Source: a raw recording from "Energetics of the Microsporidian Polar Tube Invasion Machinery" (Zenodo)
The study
The authors study the energetics of the polar tube, the invasion apparatus of microsporidian parasites. Live Anncaliia algerae spores are filmed in a polar tube firing (germination) assay in media with 0, 0.5, 1, 2, 3 or 4% methylcellulose, a thickener that raises viscosity; 0% is the control.

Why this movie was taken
It is one of many single-spore recordings collected to compare firing across viscosities; it was not selected here as an example. One greyscale transmitted-light channel, no fluorescent label (exact contrast method uncertain): brightness reflects refraction and focus. Field 51.1 by 43.7 µm, 0.1524 µm per pixel; 166 frames, 7.59 ms apart (about 132 per second), 0 to 1.25 s. Time 0 is only the clip start; the germination trigger, its timing and the temperature are unknown. The authors cropped the clip in space and time around one spore, so other spores may be in view and earlier or later events are missing. All frames are kept, with light smoothing and a fixed nonlinear contrast curve that boosts faint detail. No scale bar or clock is stated.

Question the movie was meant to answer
In medium with 1% methylcellulose, does the spore fire a polar tube during the clip, and if so, when, how fast, how far and along what path?

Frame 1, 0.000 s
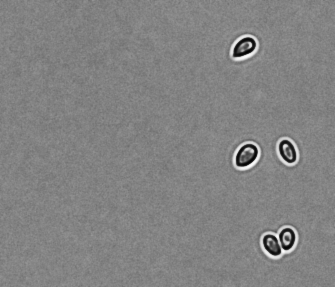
Five *Anncaliia algerae* spores sit in the thickened medium, each a dormant, single-celled parasite sealed in a tough protein and chitin wall. From other work, each spore holds the polar tube coiled under its wall, anchored at the thinner apical end, along with a posterior vacuole and the infectious sporoplasm with its nuclei. On germination, rising internal pressure, probably osmotic, is thought to rupture the apical wall and drive the tube out, turning it inside out as it lengthens. The sporoplasm then travels through this narrow conduit, normally into a host cell. Extension must overcome drag from the surrounding fluid and friction within the tube and spore, so thickening the medium with methylcellulose tests where the energy goes and whether firing slows or shortens.

At clip start, no spore shows an extended tube. All five, about 4 µm long, keep smooth, closed outlines and strongly refracting rims, with paler, mottled contents inside, consistent with spores that have not discharged. Two touch side by side; the other three lie apart. One spore tapers to a point, which might mark its apical end, but this optical outline cannot confirm that. Triggering may already be under way internally, since pressure build-up need not change the outline, and the coils are not resolved here.

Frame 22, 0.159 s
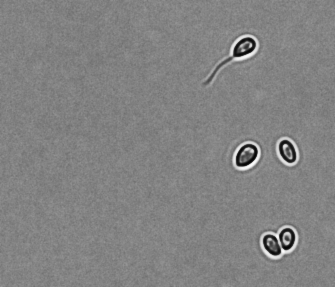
The tapered spore has germinated: its apical wall has opened and the polar tube is firing, which supports the earlier guess that the point marks the apical end. The tube first shows as a stub at this tip between 0.053 and 0.076 s, then reaches roughly 1.8 µm by 0.106 s, 3.4 µm by 0.136 s and 6 µm by 0.159 s. Extension therefore seems to accelerate, from about 40 to 100 µm/s, so drag from the thickened medium has not stalled it.

The tube keeps its earlier curved course near the spore while new length appears beyond it, as expected if it everts at its tip, although this outline cannot resolve eversion directly. Its gentle S-bend probably reflects uneven forces at the tip or the tube's own coiled history.

The spore neither recoils nor visibly shrinks; so little tube is out that most probably remains coiled inside. Its four neighbours stay closed, so firing is an individual event.

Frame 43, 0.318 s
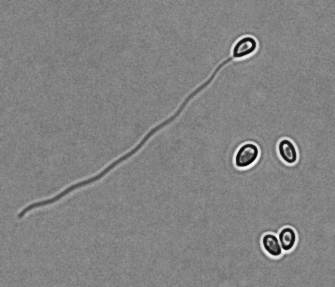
The polar tube passes through its fastest phase and then slows, reaching about 42 µm along its path, roughly ten spore lengths. Extension runs near 300 µm/s from 0.159 s, peaks around 370 µm/s between 0.182 and 0.212 s, then falls to about 100 µm/s by 0.265–0.318 s. So 1% methylcellulose permits fast, long firing. The slowdown probably combines falling spore pressure with drag and internal friction that grow with length; the movie cannot separate them.

New length still appears at the far end while established bends stay within about 0.2 µm of their places and soften slightly, further supporting tip eversion over a rigid tube being pushed out from its base.

The spore keeps its outline while its interior empties from the back: the posterior end clears and the grey body shrinks toward the apex, as if the posterior vacuole swells behind the departing contents. From about 0.27 s a paler stretch a few micrometres long also leaves the spore and runs along the finished tube, from roughly 4 to 11 µm by 0.318 s, or about 180 µm/s. It could be a gap between packets of cargo or less dense fluid moving through; a brief tilt would look similar. Other work places the start of sporoplasm transport after about half the tube is out (PMC10381864). The distal tube stays darker than the proximal part, no sporoplasm emerges, and the neighbours remain closed.

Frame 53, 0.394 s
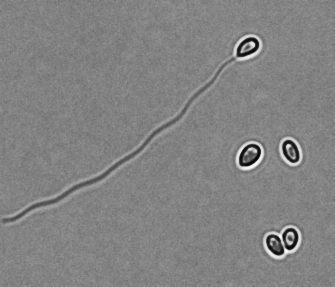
The polar tube is now reaching the end of its firing. Relative to the spore it gains only about 3 µm, bringing its path length to roughly 45 µm. Extension falls from about 70 µm/s before 0.341 s to around 25 µm/s afterwards, less than a tenth of the peak rate. The spore has probably used up most of its driving pressure or nearly all its coiled tube, while drag and friction on the long tube remain high. The movie cannot tell which is limiting.

The small hook at the tip straightens as the last length is added, whereas older bends keep nearly the same positions, which still favours eversion at the tip. All five spores shift together by about 0.5 µm, so this is drift rather than recoil.

The paler stretch inside the tube travels on to about 15 µm by 0.342 s, then fades into its surroundings, so something probably still flows outward while the tube itself has slowed. In the spore, the clear posterior space widens and the grey body shrinks by about a fifth. That body is more likely remaining sporoplasm than the posterior vacuole, which would fit the clear space behind it, although nothing here labels either. No droplet has appeared at the tip, so cargo delivery is not yet evident, and the tip is close to leaving the field. The neighbours remain closed.

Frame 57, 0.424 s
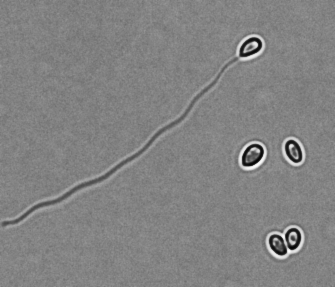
The polar tube is close to the end of firing and adds little length. All five spores drift together by about 0.45 µm, and the tube's established bends move with them. Allowing for this, the visible end advances only about 0.6 µm from the spore in 0.03 s, or roughly 20 µm/s, similar to the preceding slow phase. The visible path is now about 46 µm. Because the end lies at the field edge, some tube may be hidden beyond it, so both length and speed are uncertain.

The last few micrometres also swing sideways by about 0.3 µm, while older bends hold their shape. The newest tube may still be settling or being deflected by fluid, but the movie cannot say which.

The germinated spore keeps its outline and its grey inner body, with no sign of further emptying. No sporoplasm is seen emerging, though delivery could occur out of view. The four neighbours remain closed.

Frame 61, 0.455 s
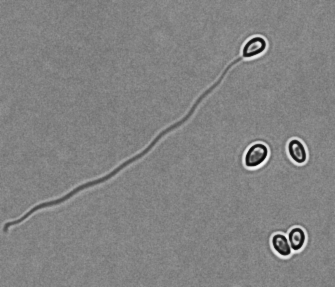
The polar tube is still lengthening slowly, and its newest segment turns sharply to form a hook at the tip. All five spores drift together by about 0.5 µm, carrying the established bends with them. Allowing for this, the hook adds about 0.8 µm in 0.03 s, roughly 25 µm/s, so the slow phase continues with no clear further deceleration. Visible path length is near 47 µm. The drift has brought the end clear of the field edge, so the earlier worry about much hidden tube now looks unlikely.

The hook grows over successive frames while the tube just behind it stays nearly in place, again favouring eversion at the tip. With little forward drive left, a weak sideways load or the tube's own curvature could probably steer the new segment, though tilt out of focus would also distort its apparent length.

The spore keeps its outline and grey inner body. No sporoplasm droplet is visible at the now exposed tip, and the neighbours remain closed.

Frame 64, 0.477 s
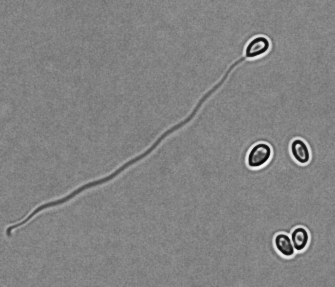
The newest end of the polar tube is now being deflected more than extended, as expected when firing force is nearly spent. All five spores drift together by about 0.45 µm. Allowing for this, the last few micrometres swing sideways, carrying the hook about 0.6 µm while it stays roughly the same size. Any added length is probably no more than 0.5 µm, or up to about 20 µm/s, close to what can be measured, so the total stays near 47 µm.

Because the segment behind the hook moves too, this interval supports tip eversion less clearly than the last one. Weak residual drive against the viscous medium, local flow, or relaxation of the tube's curvature could each bend this end. The segment also looks thinner and more brightly edged, so it may be tilting out of focus, making its length uncertain.

Older bends hold their shape, the spore keeps its grey inner body, no sporoplasm emerges, and the neighbours remain closed.

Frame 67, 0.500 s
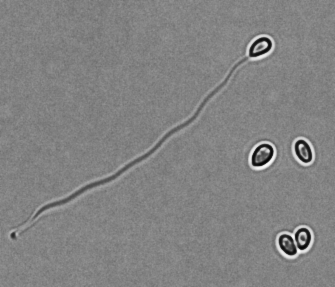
The polar tube's last few micrometres are probably turning out of the focal plane as firing ends. All five spores drift together by about 0.5 µm. Allowing for this, the tip swings sideways by roughly 0.5 µm without moving measurably farther from the spore. The final 4–5 µm fades to a pale strip with faint edges, and the hook becomes a compact dark spot, both expected if this segment tilts and the hook is viewed nearly end-on. This strengthens the earlier suspicion of tilt, so the tube could still be lengthening along the viewing axis, unseen in the projected path of about 47 µm.

The spot, under 1 µm across, could instead be the first cargo gathering at the tip. Because it develops directly from the hook and has not swollen, sporoplasm release is not established. A growing, rounded body there would support delivery.

Older bends and the spore's grey inner body persist, and the neighbours remain closed.

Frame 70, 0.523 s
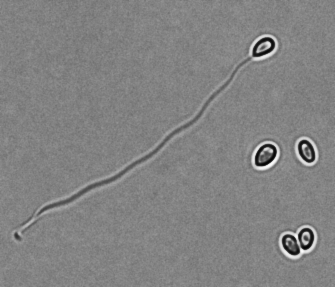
The polar tube's end reopens from a compact spot into a short bar, which makes it more likely to be the hooked tube tip than cargo gathering there. All five spores drift together by about 0.5 µm. Allowing for this, the tip stays almost in place relative to the spore while the spot lengthens only slightly, from about 1.1 to 1.4 µm, at an angle to the pale segment behind it. Sporoplasm emerging at the tip would be expected to swell into a rounded body, and this does not.

The hook may be gaining a little length, at most about 20 µm/s, or simply rotating so that more of its side is seen. The change is near the measurement limit, and the segment behind it remains pale with darker edges, consistent with continued tilt or defocus, so projection cannot separate these. Firing therefore remains nearly spent, with a visible path near 47 µm.

Older bends hold their shape, the spore keeps its grey inner body, and the neighbours remain closed.

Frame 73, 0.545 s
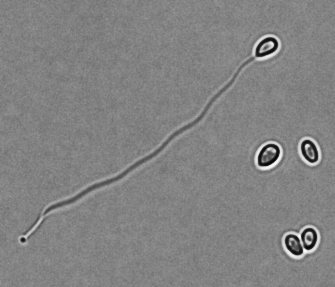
The end of the polar tube is still reorienting rather than advancing. All five spores drift together by about 0.45 µm. Allowing for this, the tip swings sideways by roughly 0.7 µm but gains less than 0.1 µm in straight-line distance from the spore, so visible firing has almost stopped and the path stays near 47 µm. The pale last segment now leaves the older tube at a sharper bend, perhaps as weak residual drive, local flow or relaxing curvature acts on the most flexible, least supported end.

The bar at the tip shrinks by 0.530 s into a round, dark spot under 1 µm across. Its earlier lengthening was therefore probably the hook rotating into view, not added tube. The spot could be the hook seen end-on, but its rounder outline makes a first trace of cargo plausible again; only continued swelling would support sporoplasm release.

Older bends and the spore's grey inner body persist, and the neighbours remain closed.

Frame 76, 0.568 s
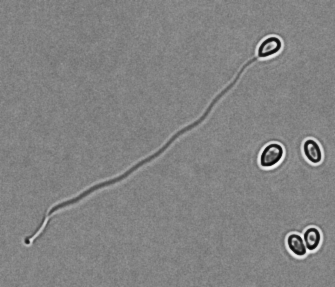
The polar tube is still bending near its end, with no measurable gain in reach, so firing looks almost finished. All five spores drift together by about 0.45 µm. Allowing for this, the tip stays at the same distance from the spore, while the bend where the pale segment begins shifts sideways by roughly 0.3 µm and the segment bows into a gentle curve. Any added length is at the measurement limit, leaving the visible path near 47 µm. A small residual push against a tip held back by viscous drag could bow this segment, but local flow, curvature relaxation or changing tilt could too.

The dark spot at the tip loses its round shape and begins to open again, from about 0.9 to 1.3 µm long, without becoming wider. A droplet of cargo would round up and swell in all directions, so this favours a hooked tip changing its angle or lengthening slowly, although sporoplasm may still be inside the tube. The germinated spore keeps its grey inner body, and the neighbours remain closed.

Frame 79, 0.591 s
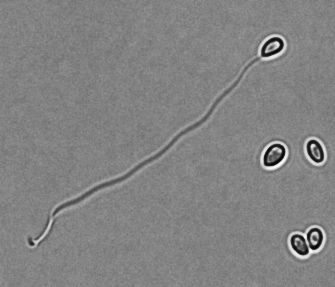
The polar tube's end is curling rather than reaching farther, so firing remains nearly spent. All five spores drift together by about 0.45 µm. Allowing for this, the bend where the pale segment begins shifts by roughly 0.3 µm, and the segment bows a little more. The spot at the tip opens progressively into a short bar about 1.3 µm long that turns back in the same direction as the bow.

This second reopening into a bar again favours a hooked tube tip over a cargo droplet, which should round up and swell. The hook may be rotating into view, or slow eversion may be adding a few tenths of a micrometre while the viscous medium resists forward movement. Tilt prevents separating these, and the visible path stays near 47 µm.

The older bends hold their shape, so the changes are confined to the newest, least supported length. The germinated spore keeps its grey inner body, no sporoplasm is seen emerging, and the neighbours remain closed.

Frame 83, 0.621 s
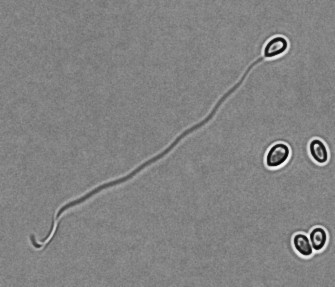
The polar tube is probably still everting slowly, and its newest length curls back on itself instead of reaching farther from the spore. All five spores drift together by about 0.5 µm. Allowing for this, the short bar at the tip opens steadily into a curved hook, growing from about 1.3 to 2.2 µm, while the pale segment behind it shortens by at most a few tenths of a micrometre. The net gain is perhaps 0.5–0.8 µm, or roughly 15–25 µm/s, bringing the visible path close to 48 µm.

Hook rotation could still contribute, but this is now longer than in the earlier reopenings, so my repeated reading that firing was almost finished may have been premature: slow extension could have been hidden by tilt. The pale segment bows further, as a weakly driven tube might when viscous drag resists its tip, although local flow or intrinsic curvature could also bend it.

The tip remains slender, with no swelling droplet, so the earlier dark spot was most likely hooked tube and not sporoplasm. The germinated spore keeps its grey inner body, and the neighbours remain closed.

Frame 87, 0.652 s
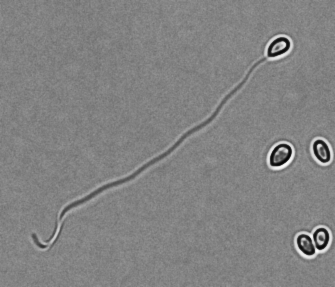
The polar tube is probably still everting slowly, because the hook at its end keeps lengthening and no longer collapses into a spot. All five spores drift together by about 0.5 µm. Allowing for this, the hook grows from about 2.2 to 2.8 µm while the pale segment behind it loses roughly 0.2 µm of visible length. The net gain is perhaps 0.4 µm, or around 10–15 µm/s, bringing the visible path to about 48–48.5 µm. Rotation into view could still explain part of this.

The tip advances about 0.3 µm while the base of the hook shifts by a similar amount toward the spore. Drag on the advancing tip could push the flexible segment back in this way, though local flow or relaxing curvature would also fit.

The tip stays slender, with no sign of sporoplasm. The spore's inner body may look slightly fainter, but too little to show that cargo is leaving. The older bends hold their shape and the neighbours remain closed.

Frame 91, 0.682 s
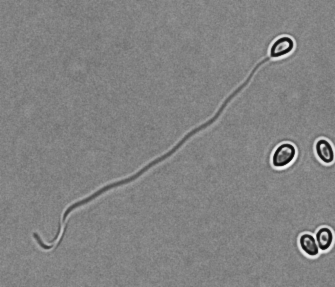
The polar tube is probably still everting slowly, with its hook lengthening for another 0.03 s. All five spores drift together by about 0.5 µm. Allowing for this, the tip moves roughly 0.2 µm away from the spore while the base of the hook shifts a similar distance back toward it. The hook grows by about 0.4 µm and the pale segment behind it shortens by at most 0.1–0.2 µm, a net gain near 0.3 µm, or about 10 µm/s. The path is now close to 49 µm.

Steady growth over three intervals makes simple hook rotation less likely as the whole explanation, although continued untilting could still contribute. The opposite movements of the tip and hook base fit a weakly driven tube pushing against viscous drag, but relaxing curvature would look similar.

The spore's inner body again looks slightly fainter, though focus could explain this. The tip stays slender without a droplet, so cargo delivery remains unseen. The neighbours stay closed.

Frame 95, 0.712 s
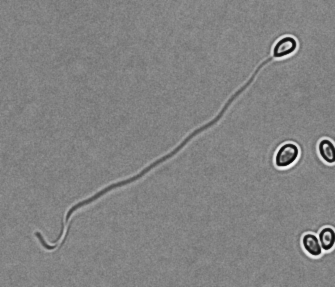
The polar tube is still lengthening, but more slowly than in the last intervals, so the late extension is fading instead of stopping abruptly. All five spores drift together by about 0.45 µm. Allowing for this, the tip moves about 0.2 µm along the hook's own direction, which hardly changes its straight-line distance from the spore. The hook grows by about 0.3 µm, or roughly 10 µm/s, bringing the path to about 49 µm.

The hook keeps its slender, open curve, so its earlier growth has not reversed, as a simple back-and-forth rotation might have done. Residual spore pressure may now barely overcome drag and friction, or little tube may remain to evert; continued untilting could also supply part of this gain.

The germinated spore still holds a small grey inner body, with no clear further fading. No droplet forms at the tip, so sporoplasm delivery remains unseen, and the neighbours remain closed.

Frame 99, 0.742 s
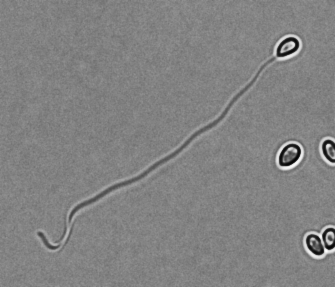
The polar tube adds only a trace of length over this 0.03 s, so firing is probably settling into its plateau. All five spores drift together by about 0.45 µm. Allowing for this, the hook gains about 0.15 µm, or roughly 5 µm/s, close to the measurement limit and about half the previous rate, and its base no longer shifts back. The path is near 49 µm. About 42 µm of this appeared within roughly 0.25 s of the first stub, so the thickened medium still allowed most of the tube to fire quickly.

The hook and older bends hold their shape, as expected if little driving force remains and the everted tube has some stiffness. Spent pressure, exhausted coils or drag balancing a weak push would all look alike here.

The tube remains paler near the spore than along its middle length, so some cargo could still be inside, though focus could also explain this. The spore's small inner body persists, no droplet forms at the tip, and the neighbours show no sign of firing.

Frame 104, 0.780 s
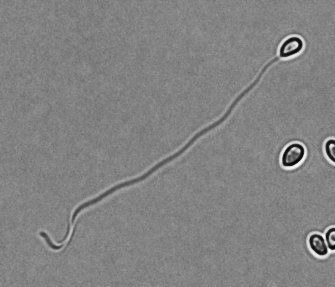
The polar tube has now reached its plateau, with no clearly measurable extension in this interval. All five spores drift together by about 0.5 µm, carrying the tube's established bends with them. Allowing for this, the hook gains less than 0.1 µm, within measurement error, so any residual extension is below roughly 3 µm/s, about a hundredth of the peak rate. The path stays near 49 µm. The late extension has therefore died away gradually, as expected if driving pressure or remaining tube runs down, but this does not show which one ran out.

Every spore in view has drifted by the same amount without turning, so the whole sample is probably moving under the camera. The shared motion therefore says little about forces on the tube, but the hook and bends keep their shape throughout.

The germinated spore still holds its small inner body, and the tip stays slender without a droplet. In other microsporidia a static phase follows elongation while sporoplasm passes along the tube, before it emerges at the tip (PMC10931468). Sporoplasm may therefore still be inside the spore or tube; its release has not been seen. The neighbours show no firing where they remain in view.

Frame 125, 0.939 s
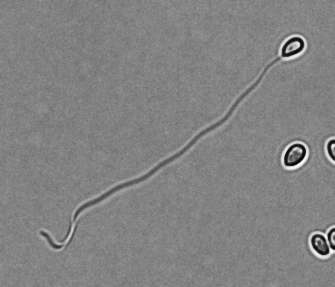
The polar tube stays essentially at its plateau, with at most a trace of late extension or straightening at its end. Relative to the spore, the tip ends up only about 0.3 µm farther along after 0.16 s, below roughly 2 µm/s, while the curve between the older tube and hook opens slightly. The hook itself gains less than 0.1 µm, so elastic relaxation or slight untilting fits at least as well as very slow eversion, and the path remains near 49 µm.

The shared drift ends early in this interval, after only about 0.3 µm. Because all the spores had moved alike, it was probably motion of the whole sample, so its end does not test whether flow was shaping the tube. The hook nevertheless persists, consistent with an everted tube that is stiff enough to hold its form or is held by the viscous medium.

The germinated spore keeps its small inner body and outline. No droplet appears at the tip, so sporoplasm delivery remains unseen. The neighbours show no firing, although two now lie partly outside the field.

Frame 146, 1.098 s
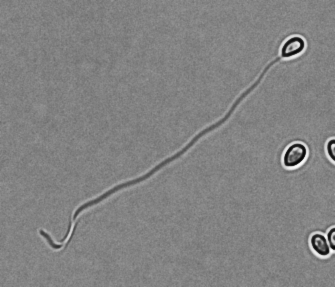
The polar tube stays at its plateau, and the system is now almost motionless. Over 0.16 s the tip shifts by no more than about 0.15 µm relative to the spore, near the measurement limit, so any remaining extension is below roughly 1 µm/s and the path stays near 49 µm. The shared drift has also essentially stopped, yet the older bends and terminal hook neither straighten nor retract. This further supports an everted tube that holds its shape without continued lengthening or flow, although the viscous medium could also slow elastic relaxation over so short a time.

An arrested tip does not mean that transport inside the tube has ended. The middle length still looks darker than the part near the spore, so cargo may remain there, but no discrete body can be followed along it. The spore keeps its small inner body, no sporoplasm droplet appears at the tip, and the neighbours remain closed.

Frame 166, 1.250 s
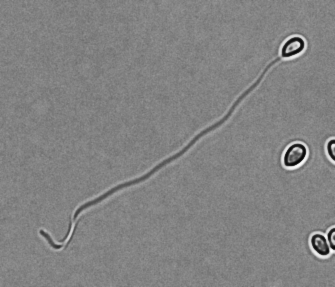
The polar tube has stopped extending within what this movie can measure. Over the last 0.15 s its tip moves no more than about 0.1 µm relative to the spore, so the path ends near 49 µm, about twelve spore lengths. The bends and terminal hook keep their shape with almost no shared drift, so the everted tube neither retracts nor visibly relaxes on this timescale.

In 1% methylcellulose, then, this spore fired after 0.053 s, peaked near 370 µm/s, and laid down most of its tube in about 0.25 s along a gently wavy path before a slow, hooked finish. Whether pressure, tube supply or resistance set the final length remains open.

The tube keeps its contrast along its whole length in this interval. In another spore recorded in this condition, the tube stayed dark through a plateau of about a second, then faded sharply as a rounded sporoplasm about 2 µm across came out of the tip. By comparison, this tube is probably still loaded and the clip ends before delivery. The spore keeps its small inner body, no sporoplasm emerges, and no neighbour is seen to fire, although two are partly out of view.

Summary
A microsporidian spore stores its infectious sporoplasm and a coiled polar tube inside a stiff wall. On germination, internal pressure, probably osmotic, is thought to evert the tube into a conduit for the sporoplasm.

Here one *Anncaliia algerae* spore of five fired from its pointed apical end, first showing a stub between 0.053 and 0.076 s. Extension peaked near 370 µm/s at 0.182–0.212 s, reached about 42 µm by 0.318 s, then slowed steeply. New length appeared at the far end while older bends held their places, consistent with tip eversion. From about 0.45 s the newest tube hooked, tilted out of focus and probably crept forward at 10–25 µm/s, fading gradually to a plateau near 49 µm by about 0.76 s. It held its shape to 1.250 s.

Falling pressure, dwindling coils and growing resistance could each explain the slowdown. The spore emptied from its posterior end within an unchanged outline, and a paler stretch ran outward inside the tube at 0.27–0.35 s, but no sporoplasm emerged. The tube stayed dark to the end, so it was probably still loaded. The four neighbours were not seen to fire.

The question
Yes: a spore fires in 1% methylcellulose, and the movie answers this clearly. The spore is closed at 0.000 s, and frames between 0.053 and 0.076 s show the tube's start. Frames from 0.159 to 0.318 s show the fast phase, peaking near 370 µm/s. The 0.455 s frame shows a gently wavy path of about 47 µm ending in a new hook; 0.780 to 1.250 s show the plateau near 49 µm, about twelve spore lengths.

Late speed and final length are only partly answered, because the tilted end is seen in projection. The delay after triggering is unknown, and this one spore cannot show what viscosity changed.

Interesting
1. A paler stretch a few micrometres long travels along the finished tube from about 4 to 15 µm between 0.28 and 0.34 s, at roughly 180 µm/s, while the tip itself has slowed to about 100 µm/s or less. It may be a gap between packets of cargo or a pulse of thinner fluid; a passing tilt of the tube is the rival. Confidence is fairly high for the movement and low for its cause. Labelled nuclei and membrane filmed at this rate would test it.

2. The fired spore clears from its posterior end, and its grey inner body keeps shrinking after extension nearly ends, by over 40% between 0.455 and 1.250 s, while a neighbour's interior barely changes and the fired spore's outline stays constant. A swelling posterior vacuole may be pushing contents out within a stiff wall. Confidence is fairly high for the shrinkage and low for its cause. Separate nuclear and vacuole-membrane labels would distinguish the possibilities.

3. The tube's last few micrometres hook slowly while older bends hold. Drag buckling a weakly driven tip is one idea, but tubes in two recordings without methylcellulose also end in hooks or coils, so added viscosity is not required. An intrinsic curl of the terminal tube is a rival, and tilt distorts the view. Confidence is low for the mechanism. Fast three-dimensional imaging across viscosities would test it.

